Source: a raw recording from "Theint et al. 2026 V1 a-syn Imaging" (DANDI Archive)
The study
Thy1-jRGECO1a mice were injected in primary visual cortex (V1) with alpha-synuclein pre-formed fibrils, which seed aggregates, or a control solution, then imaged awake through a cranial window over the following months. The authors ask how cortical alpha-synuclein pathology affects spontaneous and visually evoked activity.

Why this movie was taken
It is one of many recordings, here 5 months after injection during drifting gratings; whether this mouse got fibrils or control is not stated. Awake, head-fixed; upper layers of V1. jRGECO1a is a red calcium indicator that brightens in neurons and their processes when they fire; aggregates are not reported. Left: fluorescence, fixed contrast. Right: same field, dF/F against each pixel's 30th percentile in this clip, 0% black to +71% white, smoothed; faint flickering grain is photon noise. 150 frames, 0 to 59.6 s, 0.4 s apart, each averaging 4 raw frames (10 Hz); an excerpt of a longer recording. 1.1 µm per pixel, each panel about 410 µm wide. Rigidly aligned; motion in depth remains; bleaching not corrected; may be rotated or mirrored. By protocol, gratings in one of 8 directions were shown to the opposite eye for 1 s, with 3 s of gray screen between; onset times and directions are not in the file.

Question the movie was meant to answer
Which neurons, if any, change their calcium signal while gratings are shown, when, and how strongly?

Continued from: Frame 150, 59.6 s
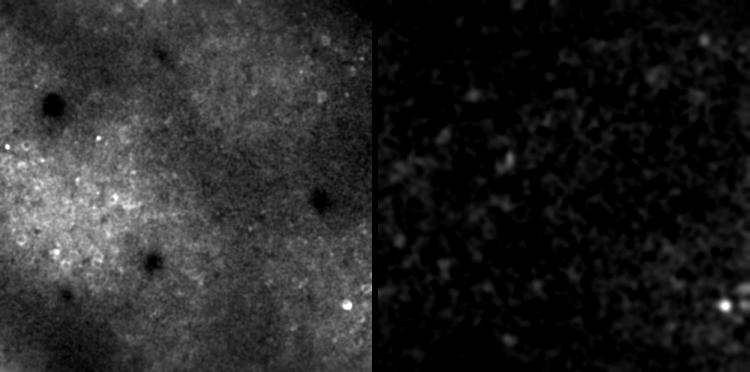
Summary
Pyramidal neurons in upper V1 spike, calcium enters, and jRGECO1a brightens, then dims as calcium is cleared, within a few tenths of a second in Thy1-jRGECO1a mice [PMC6181368]. Here, firing stayed sparse and kept changing hands, but it was not randomly timed. Neuropil and active somata swelled together about every 4.0 s, for example near 3.2, 11.2, 15.2, 19.2, 23, 35.2, 39.2, 43.6, 46.8, 51.6 and 54.6 s. One neuron near the lower far edge fired repeatedly throughout, at 1.6–2.4, 5.6–6.4, 21–22, 25.6, 29–31, 35, 38.4, 47.2, 53 and 57–59.6 s.

The field-wide dark spells (0.4, 17.6–18.8, 33–34, 35.6–37.6, 45.2–46.4, 50.0–50.8 s) left rings and static spots in place, so they are probably lulls in shared input rather than motion; slight focus changes remain possible. A clear plane shift occurs only around 46.8–48.8 s, with a smaller one at 43.2–44.4 s, and both accompany bright frames.

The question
The movie gives a fairly strong answer for the population and a partial one for single cells. A 4.0 s rhythm is the strongest one in both neuropil and somatic activity (about 6% of tissue brightness from trough to peak), and it persists when the shifted frames are left out. It is absent from a black-screen recording of the same mouse and from another mouse's, while neuropil in three other grating recordings also peaks at 4.0 s. Vessels stay dark, so stray screen light is not the source. Gratings are therefore very probably driving this cortex, as expected since V1 neuropil responds reliably to moving gratings [PMC5519560], although stimulus-locked movement or arousal could contribute.

The strongest cells reached the +71% display ceiling, so true peaks may be higher: the far-edge burster, the touching pair below it (22.4–22.8, 42.0–42.8 s), the soma above it (31.2–31.6 s), the lower-vessel soma (43.6–44.4 s) and several patch somata (47.2–47.6, 54.8–55.2 s). Without onset times and directions, which cells respond to which grating cannot be assigned. The clip also cannot reveal treatment or pathology.

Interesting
1. Three neurons far apart, beside the larger upper vessel, in the upper field and beside the lower vessel, fired together at 31.6, 39.2 and 43.6–44.0 s, close to whole stimulus cycles apart and more correlated than 99% of cell pairs. They could share a preferred direction or be recruited together by arousal. I am fairly confident they are co-active, less so why. Stimulus directions and running or pupil data would tell.

2. The far-edge burster and its neighbour below are not reliably coupled: both fire at 38.4 s, the neighbour follows the burster at 22.4 s and precedes it at 34.4 s, and the burster is only weak at 42.0 s. The burster's uneven spacing suggests intrinsic excitability or broad input besides any grating response. Trial-by-trial responses to each direction would test it.

3. Two compact bright spots along the patch's upper border keep their brightness when neuropil falls by more than 10%, and weaken only when the plane shifts. They are therefore probably not calcium-reporting dendrites. Autofluorescence or non-responsive jRGECO1a, which can accumulate in lysosomes [PMC4846379], would fit. A second emission channel and later histology, including alpha-synuclein staining, would identify them.

